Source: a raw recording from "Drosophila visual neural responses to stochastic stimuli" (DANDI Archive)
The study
The authors altered ion channel expression in single cell types of the Drosophila motion-detection circuit and asked how input timing sets the speed tuning of direction-selective T4 (light edges) and T5 (dark edges) cells. Tm3 is one of the excitatory inputs to T4.

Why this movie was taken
It is one of many recordings collected to compare T4/T5 responses between manipulated and control flies. By its label (T4T5_GC6f_Tm3) this is a genetic control, Tm3 driver with no manipulation; female. The optic lobe of a living fly is imaged by two-photon microscopy (930 nm). T4 and T5 express GCaMP6f, brighter as calcium rises. Left: fluorescence, fixed contrast. Right: dF/F against each pixel's 25th percentile in this clip, from -33.4% (black) to +416.3% (white), dim pixels damped. The clip is the first 780 of 12762 raw frames, 4 averaged per frame: 195 frames, 0 to 59.69 s, about 0.31 s apart if the stated 13 Hz is right (the series header says 3 Hz). Smoothed 1 px, enlarged 2x; scale unknown; orientation may be rotated or mirrored. Frames appear already motion-corrected, so black margins and jumps can occur; bleaching is uncorrected. Visual stimuli were used, but their content and timing in this clip are not stored; horizontal stripes or uniform flicker are probably stray stimulus light. The clip was not chosen for its content.

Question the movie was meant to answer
Does calcium in the labelled T4/T5 neurons change during the session, and if so where, when and for how long?

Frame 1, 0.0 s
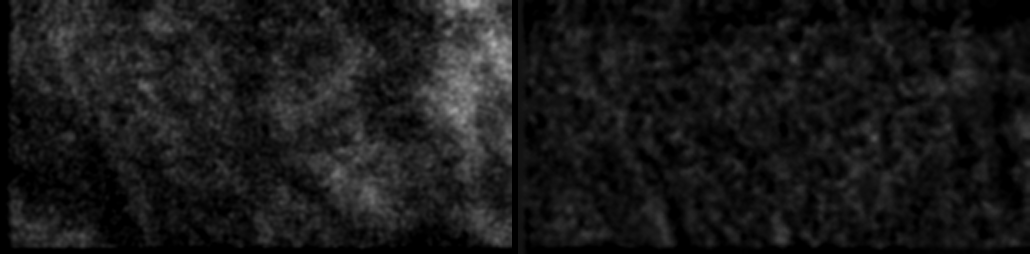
T4 and T5 are the fly's first direction-selective neurons on the pathways for light and dark moving edges. T4 dendrites sit in the medulla, where Tm3, Mi1 and slower or inhibitory inputs meet. T5 dendrites sit in the lobula, and both cell types send axons to the four direction-specific layers of the lobula plate. Inputs from neighbouring points in visual space arrive with different delays, so motion in the preferred direction depolarises the cell most and calcium enters through voltage-gated channels. GCaMP6f reports that calcium, with a decay of a few hundred milliseconds that blurs fast events. The study asks how input timing sets the preferred speed; this fly carries the Tm3 driver without manipulation, so it should show the circuit's normal behaviour.

At this moment the T4/T5 population is near rest. Resting GCaMP fluorescence outlines diffuse neuropil, separated by darker bands and strongest along one edge, probably where labelled neurites are denser or better in focus. I cannot assign these patches to medulla, lobula or lobula plate with confidence. The dF/F is low throughout, and the close-up holds only fine mottling consistent with photon noise, with no terminal or layer standing out. One frame cannot exclude weak activity, since baseline is each pixel's own 25th percentile.

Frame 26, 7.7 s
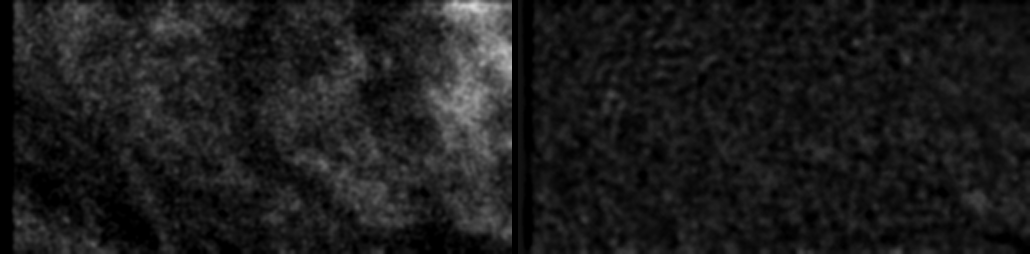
The T4/T5 population stays near rest for these eight seconds, with no sustained or widespread calcium rise. The resting GCaMP6f pattern persists, and the brightest neuropil keeps its overall level while its fine texture reshuffles from frame to frame, as expected from photon noise and small brain movements. A response across many columns should outlast one frame and lift a connected patch of neurites, because the indicator decays over a few hundred milliseconds. Either no effective motion stimulus reached the imaged cells, or their calcium stayed below detection; the clip cannot separate these.

Two weak local features qualify this. A thin oblique neurite or tract edge, slightly raised in dF/F at the start, fades by about 5 s; its paired dark border at 0 s suggests tissue displacement rather than calcium. At 7.7 s a small spot near the lower end of the bright neuropil rises just above the mottling. It could be a few terminals beginning to respond, but one frame does not establish that.

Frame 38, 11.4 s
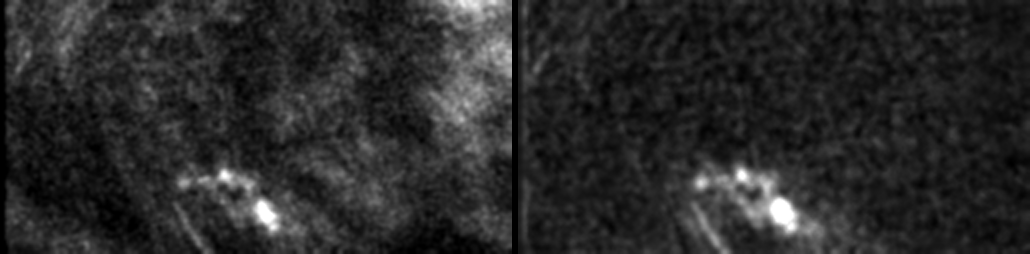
A small group of labelled T4/T5 neurites now shows the first strong response, with calcium rising steeply. At 10.8 s only a faint patch had risen, close by at the lower border of the field. At 11.1 s the first varicosities are already near 400% dF/F, and by 11.4 s connected varicosities a step farther in stand as high. A thin process beside them also brightens. The bright neuropil stays in place with its texture unchanged, so calcium entry through voltage-gated channels explains this far better than movement.

From about 8 s a faint light has been growing equally in labelled neuropil and in the dark gaps between, which calcium cannot do. It is probably stray light from a brightening stimulus screen, as when a light edge moves in. T4 cells answer brightness increments and T5 cells decrements (PMC5582866), so these are more probably T4 neurites, recruited where the edge crosses their receptive fields in the preferred direction. I cannot tell dendrites from terminals.

The spot at 7.7 s did not persist. Oblique fibres at the opposite side brighten modestly from 9.2 s, soon after the light begins to rise, and may be axons of cells reached earlier.

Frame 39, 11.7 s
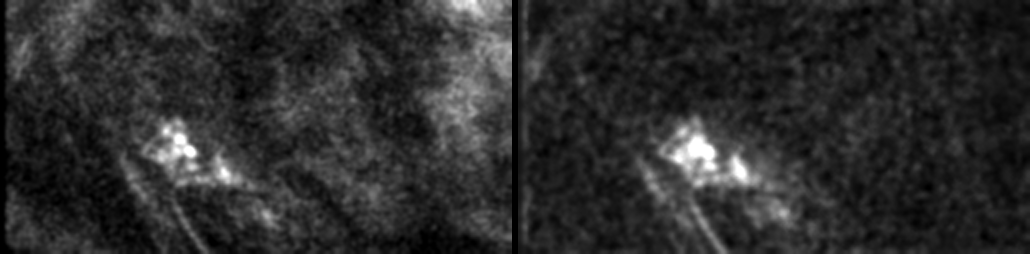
Calcium is now high in a neighbouring set of labelled neurites, while the group that led at 11.4 s is already fading. The largest varicosity loses about two thirds of its signal within one frame but remains as a dimmer spot in the same place. A dense cluster of varicosities farther from the lower border rises as high, and a smaller one between them stays bright.

If these neurites belong to successive columns, a moving edge crossing adjacent receptive fields would recruit T4/T5 cells in this order, with calcium channels opening in each as the edge passes. The stray light shared by tissue and gaps keeps rising, as a light edge crossing the screen would make it, which favours T4.

The speed of the loss fits calcium clearance. GCaMP6f signals in mammalian dendrites halve in roughly 0.3 s (from the comparison in PMC5138832), close to the fall seen here. Thin parallel processes beside the cluster also appear longer and brighter and could be axons of the active cells. The brightest neuropil keeps its place and texture, so neither movement nor population-wide activation explains the change.

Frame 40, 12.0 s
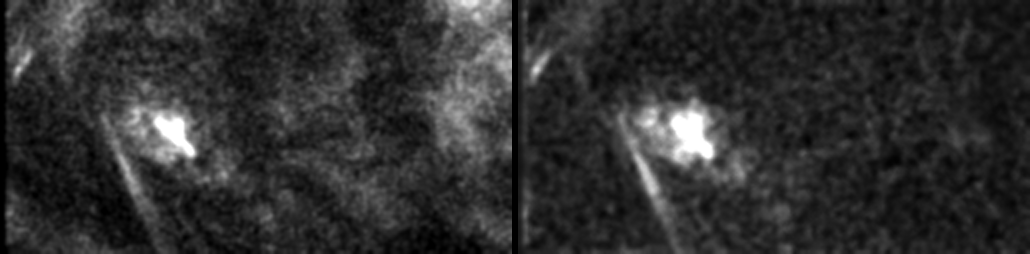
The calcium signal again sits farther from the lower border, the third step in the same direction in about 0.6 s. The varicosity between the two earlier groups has lost most of its signal, and the first group is fading toward baseline. The dense cluster stays at the top of the dF/F range and now forms a compact, merged core, while fainter neurites on its far side begin to brighten. An edge crossing successive T4/T5 columns would recruit cells in this order, and the steps are nearly equal, as expected of an edge moving at constant speed over a retinotopic map.

One of the paired thin processes fades while its neighbour brightens and extends, and a separate oblique fibre at the field edge brightens at the same moment. Neighbouring axons becoming active in turn would do this. Neurites slanting through a moving focal plane could look similar, but the bright and mid-field neuropil keep their detailed texture and shift by only a fraction of a varicosity's width, so a depth change of that size is unlikely.

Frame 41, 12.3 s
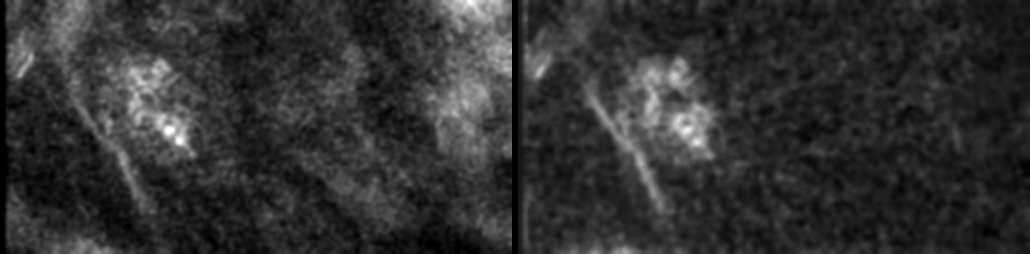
The wave of calcium passes on to the next T4/T5 neurites, one further step of the same size. The dense cluster has lost about two thirds of its signal in 0.3 s, leaving small bright spots and a loop around a darker centre, while a looser network of neurites on its far side lights up. As the brightest swellings clear their calcium, thinner and less active neurites that were hidden in the merged core become visible, so the change in structure needs no movement. The loss itself is what GCaMP6f decay allows.

The sharp stretch of the neighbouring thin process has moved along and sideways in the same direction. Since the bright and mid-field neuropil keep their arrangement, this is more probably a neighbouring axon becoming active than one fibre displaced, although single axons cannot be followed here.

Labelled tissue at the lower border, on the side of the oblique fibres, also brightens, and the fibre at the field edge is well above rest. Several parts of the labelled cells, probably terminals, axons and other branches, are therefore active while the edge passes.

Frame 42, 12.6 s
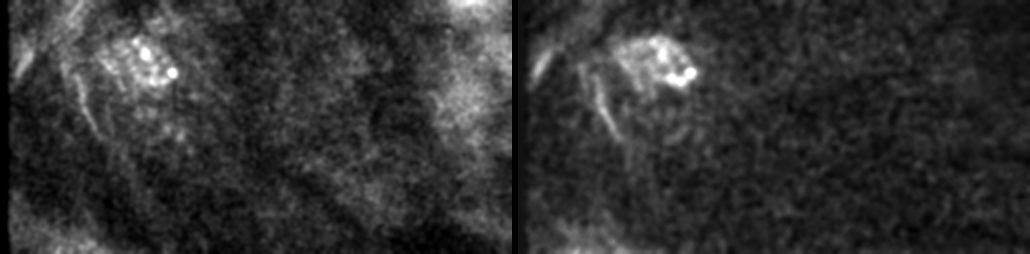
The calcium wave moves on again through the labelled T4/T5 neurites, to its fifth position since 11.4 s. The spots that led at 12.3 s are close to baseline, having lost about two thirds of their signal per frame, which is within reach of calcium clearance and GCaMP6f decay. Farther along, a compact mesh of neurites around dark gaps has appeared, with a few round varicosities on one edge near the top of the dF/F range. An edge sweeping at steady speed across the eye would recruit successive columns in just this way.

The neighbouring thin process again shifts with the cluster and loses its lower stretch, as expected if axons of successive columns carry calcium in turn. The labelled tissue at the lower border and the oblique fibre at the field edge reach their own peaks now.

The brightest neuropil, on the opposite side, keeps its texture but rises by about 10% over the shared stray light in its lower and middle parts. A weak, delayed response there is possible. The stray light has almost finished rising, so the light edge has probably crossed most of the screen.

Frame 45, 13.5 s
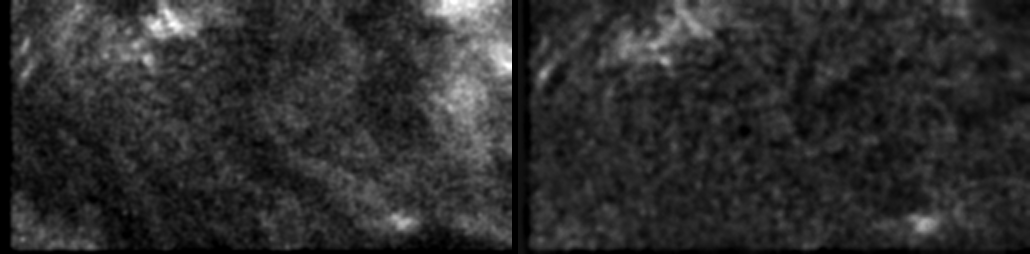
The wave reaches the last labelled neurites in view and calcium falls. By 12.9 s, T4/T5 varicosities form an oblique row at the top of the dF/F range near the upper border. They hold nearly the same place at 13.2 s, and by 13.5 s the whole row has fallen to a faint patch, as calcium clearance with GCaMP6f's few-hundred-millisecond decay would produce. They are probably axon terminals along one lobula plate layer, but I cannot confirm that. From 10.8 s the sequence has crossed the field in about 2.5 s at nearly constant speed.

The thin process beside the row shortens and vanishes, and the oblique fibre at the field edge fades with it, so the axons clear their calcium too. The brightest neuropil carries a weak rise of roughly 10–15%, later than the row and last at its upper margin. A small tissue shift blurs the image at 13.5 s and may exaggerate that.

Far from the row, near the lower end of the mid-field neuropil, a small patch rises to more than twice its resting signal at 13.2 s and stays there at 13.5 s. It is probably a few newly active neurites, since it holds its place while the tissue shifts slightly.

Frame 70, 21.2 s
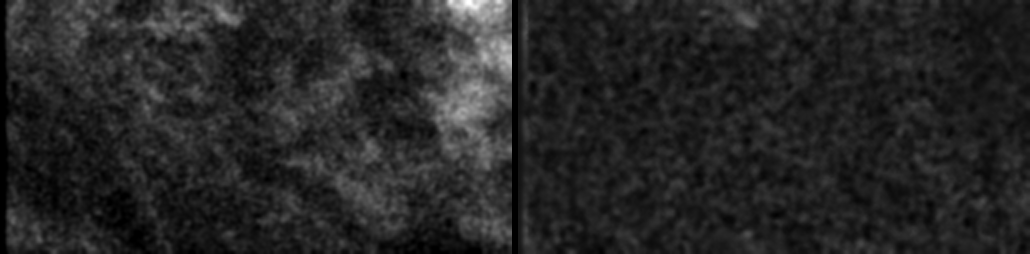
The T4/T5 population returns to rest by 14.8 s and stays there through 20 s, with no sustained or widespread calcium rise. The fading row, the oblique fibres at the field edge and the small patch near the lower border are all gone within about 1.3 s. The patch falls to under half in one frame and to rest in the next, a time course GCaMP6f decay allows. The smeared mid-field neuropil of 13.5 s becomes distinct again as a small tissue shift settles, which adds to the change but need not have caused the signal.

A uniform signal of about 20% dF/F outlasts the response throughout this quiet period. It adds the same brightness to dark gaps as to the brightest neuropil, so it is not calcium but probably light from a screen left bright after the edge has passed. T4/T5 cells are silent under this steady light, as expected of neurons that answer moving edges.

From 20.9 s a small group of neurites at the upper border brightens weakly, beyond where the row ended, as the stray light starts to fall. It could be the start of another response.

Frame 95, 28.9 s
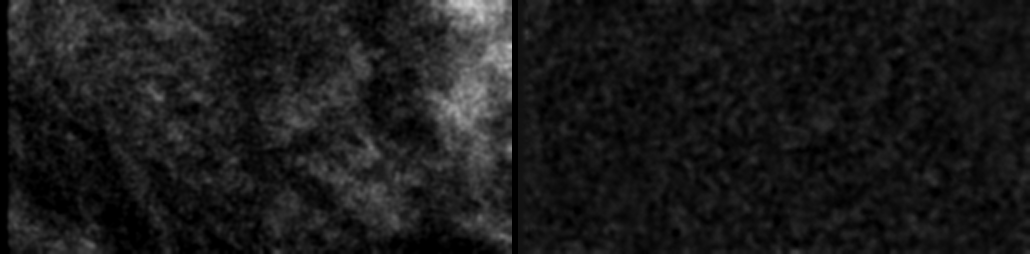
A second wave of calcium crosses the labelled T4/T5 neurites, then they return to rest by 26.5 s and stay there through 28.9 s. The weak group at the upper border persists until 23.1 s, when neurites at the lower border light up in two regions. By 23.7 s a dense cluster farther in approaches the top of the dF/F range, together with a weaker patch in the mid-field neuropil and the oblique fibres at the field edge. The cluster's signal then steps inward every 0.3 s and ends near the upper border at 25.2 s.

This repeats the direction and much of the path of the first episode about 12 s later, and the resting neuropil keeps its place. Here, however, the stray light shared by tissue and gaps falls, from about 20% dF/F to none by 26.5 s. A dark edge moving the same way would do that, and it should drive T5 (PMC5582866). T4 and T5 cells with the same preferred direction send axons to the same lobula plate layer, which would explain the shared path.

The mid-field neuropil rises by about 30%, several times more than during the first episode. It may hold T5 dendrites of the lobula, serving the same part of the visual field.

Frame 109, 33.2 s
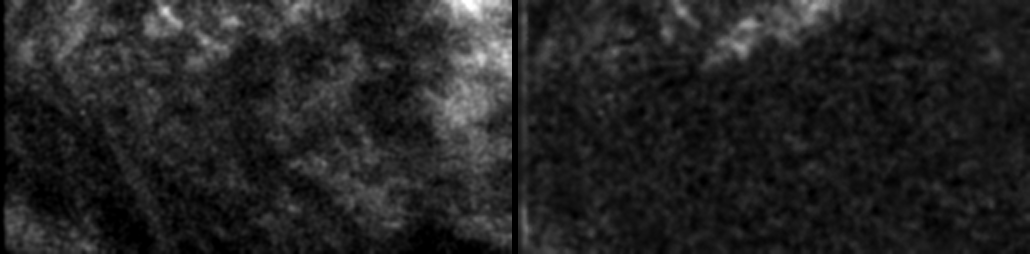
The T4/T5 population rests for about three more seconds, then a connected band of labelled neurites at the upper border brightens by 33.2 s. Nothing there stands above the mottling at 32.6 s, so the rise takes at most about 0.6 s, as expected if voltage-gated channels open in several neighbouring cells together. The band reaches roughly the middle of the dF/F range and has a fairly sharp oblique lower edge, which may follow a layer or the limit of the stimulated columns.

The stray light shared by tissue and gaps begins to rise again from about 32 s, after some five dark seconds. That is the sign of a new light edge entering the screen, so T4 is again the likelier cell type. Both the light and the calcium therefore follow a schedule, with changes about 12 s apart, which makes a repeating visual stimulus much more likely than spontaneous firing.

The brightest neuropil, the mid-field patches and the oblique fibre keep their places, so movement is too small to produce the band.

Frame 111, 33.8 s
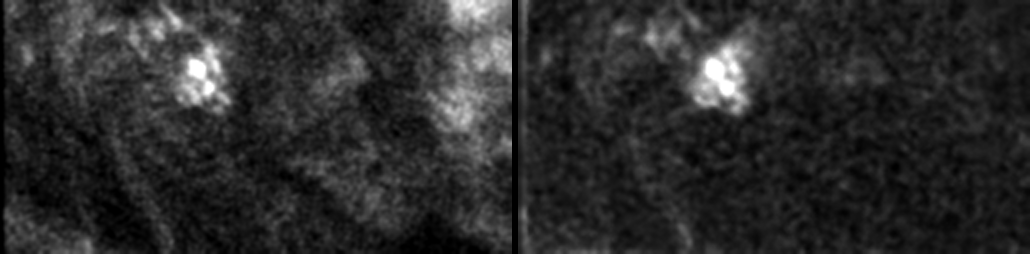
A compact group of labelled T4/T5 neurites now responds strongly, and activity spreads from the upper border inward. By 33.5 s the far part of the earlier band is fading while varicosities at its inner end reach the top of the dF/F range. By 33.8 s the upper ones have dimmed and further swellings nearer the lower border have lit up. The largest varicosity holds its place in both frames, so calcium entry in fixed, successively recruited neurites explains this step. An edge crossing neighbouring receptive fields would do this.

The order runs opposite to that of the first two episodes, and the active strip also lies elsewhere. At the same distance from the upper border it is displaced toward the mid-field neuropil by about a tenth of the field's width. T4/T5 cells of each preferred direction end in their own lobula plate layer (PMC5582866), so a light edge moving the opposite way and driving terminals of a neighbouring layer fits both observations. I cannot identify the layer.

The oblique fibre begins to brighten as well, while the surrounding neuropil stays where it was.

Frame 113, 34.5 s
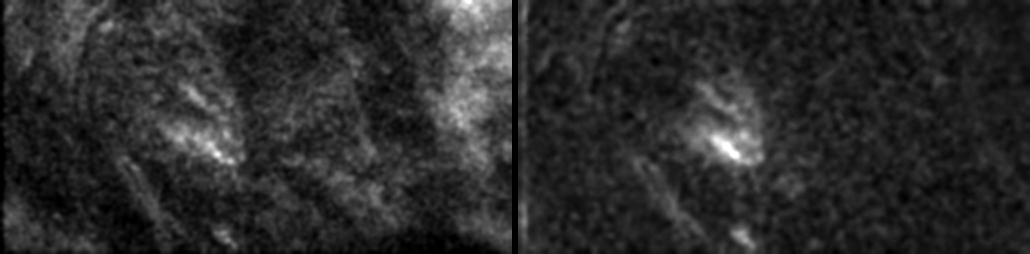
The calcium wave continues through the labelled T4/T5 neurites toward the lower border. The two brightest varicosities of 33.8 s fall to about half or less at 34.2 s and to a small remainder at 34.5 s, each in its own place. As they dim, short oblique neurites around dark gaps become visible, and at 34.5 s another oblique band is bright nearer the lower border, up from little signal 0.3 s before. Successive columns reached by an edge would switch on and off in this way, and the rate of loss fits GCaMP6f decay.

Paired thin fibres beside the strip brighten at 34.2 s and then weaken, probably axons of cells the edge has just passed. The mid-field and bright neuropil match their resting arrangement closely throughout, so a focus shift is an unlikely cause of the travelling signal.

A new spot at the lower border lies near where the first episode began. The brightest neuropil shows a weak rise of about 10% around 33.8–34.2 s, faint beside the strip's response but present.

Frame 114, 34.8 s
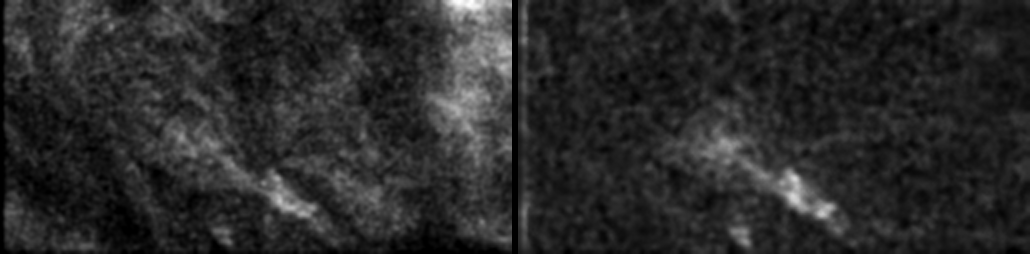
The T4/T5 signal moves on again toward the lower border, as an edge reaching further columns would drive it. The band that was brightest at 34.5 s has fallen to a diffuse patch with about 40% of its signal, the remainder expected from GCaMP6f decay. A thin strand now runs from it to a forked group of varicosities where there was only faint signal 0.3 s earlier. These lie on the same oblique path the wave has followed since 33.2 s.

The paired thin fibres nearly vanish in step with the band, which suits axons clearing their calcium after the edge has passed. The bright neuropil holds its place and detailed texture, so nothing suggests a change of focal plane at this moment.

The spot at the lower border holds its place, slightly dimmer. It may belong to another part of the same cells, or to cells whose receptive fields the edge reached slightly earlier.

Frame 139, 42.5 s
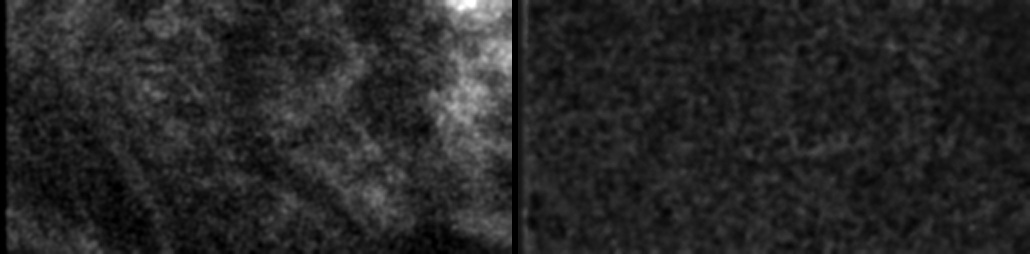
The third wave reaches the lower border and the labelled T4/T5 neurites fall silent. At 35.1 s the forked varicosities form a bright strand running to the border itself. By 35.4 s only a faint patch remains, and by 36.0 s this and the lower-border spot have sunk into the mottling. GCaMP6f decay after voltage-gated channels close accounts for this clearance, and the mid-field patches and dark bands hold the same places after the signal as before it.

A small group at the upper border rises again, to under twice its resting signal at about 37 s, and is gone by 39 s. The upper margin of the brightest neuropil is modestly raised from about 36 to 40 s. These are weak, local events of uncertain cause, partly blurred by small tissue shifts near 36 s.

The population otherwise stays at rest through 42.5 s. The stray light settles at about 20% dF/F above its dark level and remains there, so the screen is probably bright and still. Each wave occurs while the light is changing and each quiet period while it is constant, as expected of cells that need a moving edge.

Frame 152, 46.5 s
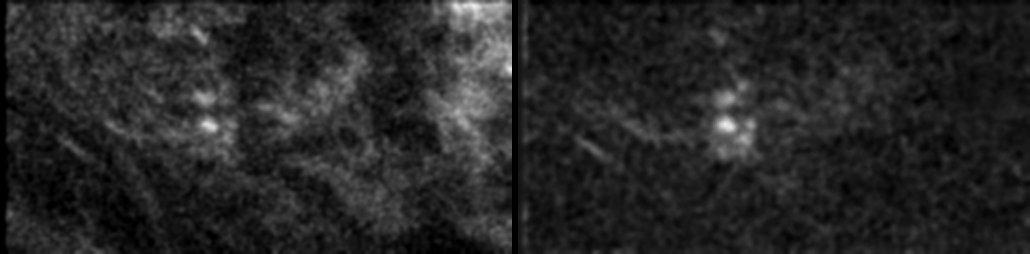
The T4/T5 neurites stay at rest for nearly three more seconds, then a fourth episode begins. A faint rise at the upper border at 45.2 s becomes bright varicosities just inside it by 45.8 s. By 46.5 s most of these have faded, and a new cluster nearer the lower border reaches the upper part of the dF/F range. The order and much of the path match 33.2–34.8 s, about 12 s earlier.

This time the stray light shared by tissue and gaps is falling, from about 44.6 s, as when a dark edge crosses the screen. T5 cells with the same preferred direction as the T4 cells of the third episode would respond, with terminals in the same layer.

The mid-field neuropil brightens weakly and diffusely in step, first near the upper border and then farther in, while its patches largely keep their places. An edge crossing successive columns, seen in two neuropil regions mapping the same visual space, would do this as voltage-gated channels open in each column in turn. An oblique fibre and thin processes beside the cluster also brighten, probably axons, and the brightest neuropil shows no response.

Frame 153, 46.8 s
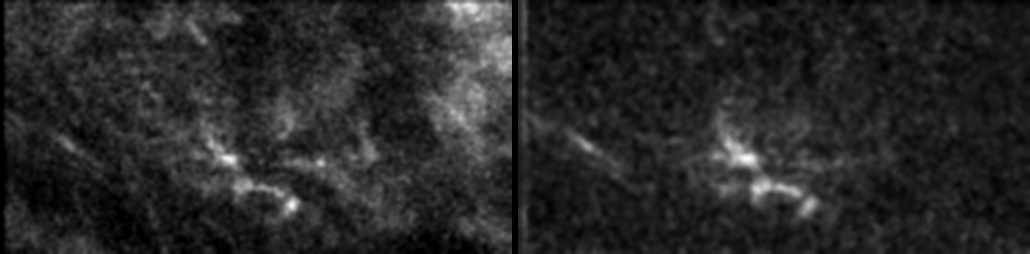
Activity in the labelled T4/T5 neurites moves again toward the lower border. The swellings that led at 46.5 s fall to about two fifths of their signal, while a short oblique band and a curved, beaded strand rise high in dF/F from near the mottling. The beads look like varicosities along one or a few neurites, perhaps axon terminals, but I cannot confirm that. An edge reaching the next columns could open their calcium channels together. The strand lies near the forked varicosities of 34.8 s and comes 12 s later, which fits a repeating stimulus.

The fall of the earlier swellings within 0.3 s is within the range of GCaMP6f decay and matches the rate in the previous episodes. A thin horizontal process also appears in the mid-field neuropil, where the bright patches change because neurites there are active too. One of the two oblique fibres at the field edge fades as the other strengthens, which neighbouring axons active in turn would produce. The brightest neuropil matches its resting texture closely, so a depth shift is not needed to explain any of this.

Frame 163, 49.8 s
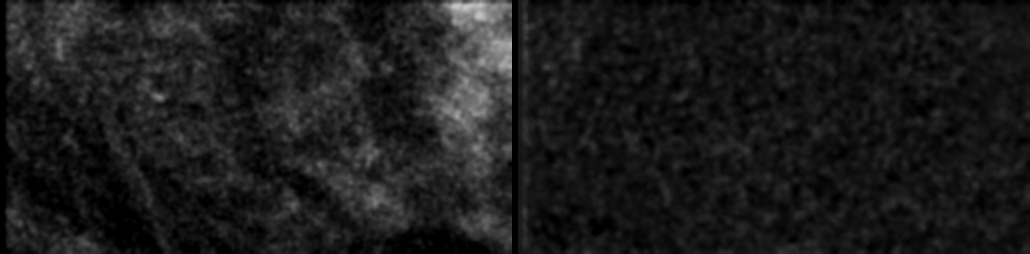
The fourth episode ends, and the labelled T4/T5 neurites are back at rest by 48.3 s, staying there through 49.8 s. At 47.1 s the wave peaks near the lower border both in the strip and in the mid-field neuropil, which reaches its strongest response of the episode. By 47.4 s the strip is fading, and a few bright varicosities remain at the lower end of the mid-field neuropil. The signal therefore finishes at the lower border in both regions, as expected if an edge leaves the last stimulated columns and calcium is then cleared. The whole episode lasted roughly 2.5 s.

The oblique fibre at the field edge outlasts the cluster. Its signal spreads along its length at 47.4 s, then shrinks to its outer end by 47.7 s. These are probably neighbouring axons active in turn, since the bright neuropil and the dark bands hold their places throughout.

The stray light goes on falling and reaches its dark level by about 50 s. The mid-field neuropil has now responded clearly during both falls in light and little during both rises, which suggests T5 dendrites in the lobula.

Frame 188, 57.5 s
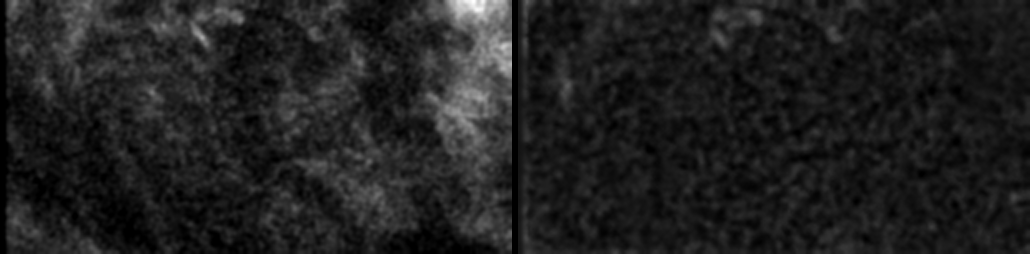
The T4/T5 neurites rest for at least 6.5 s more, then show weak activity as the stray light starts to rise again, from about 56 s. By 57.5 s, a hooked group of neurites and a separate small spot at the upper border rise weakly in dF/F, with nothing comparable there at 56.3 s. A faint elongated patch near the field edge, in the region of the oblique fibres, rises too, so two regions respond together. The returning light suggests another light edge entering the screen, with calcium channels opening in the first few cells it reaches.

The pattern resembles 9.2 s, about 48 s earlier, when weak signals in the same two places preceded the first episode. Weak activity at the upper border has come before waves travelling either way, so it does not by itself tell the direction of the edge.

The tissue is not completely still. A weak dF/F rise at the lower margin of the brightest neuropil at 55.1 and 56.3 s accompanies a changed outline of the dark gap beside it and a softer oblique fibre, so slow drift explains it better than calcium. By 57.5 s the neuropil has its usual arrangement again.

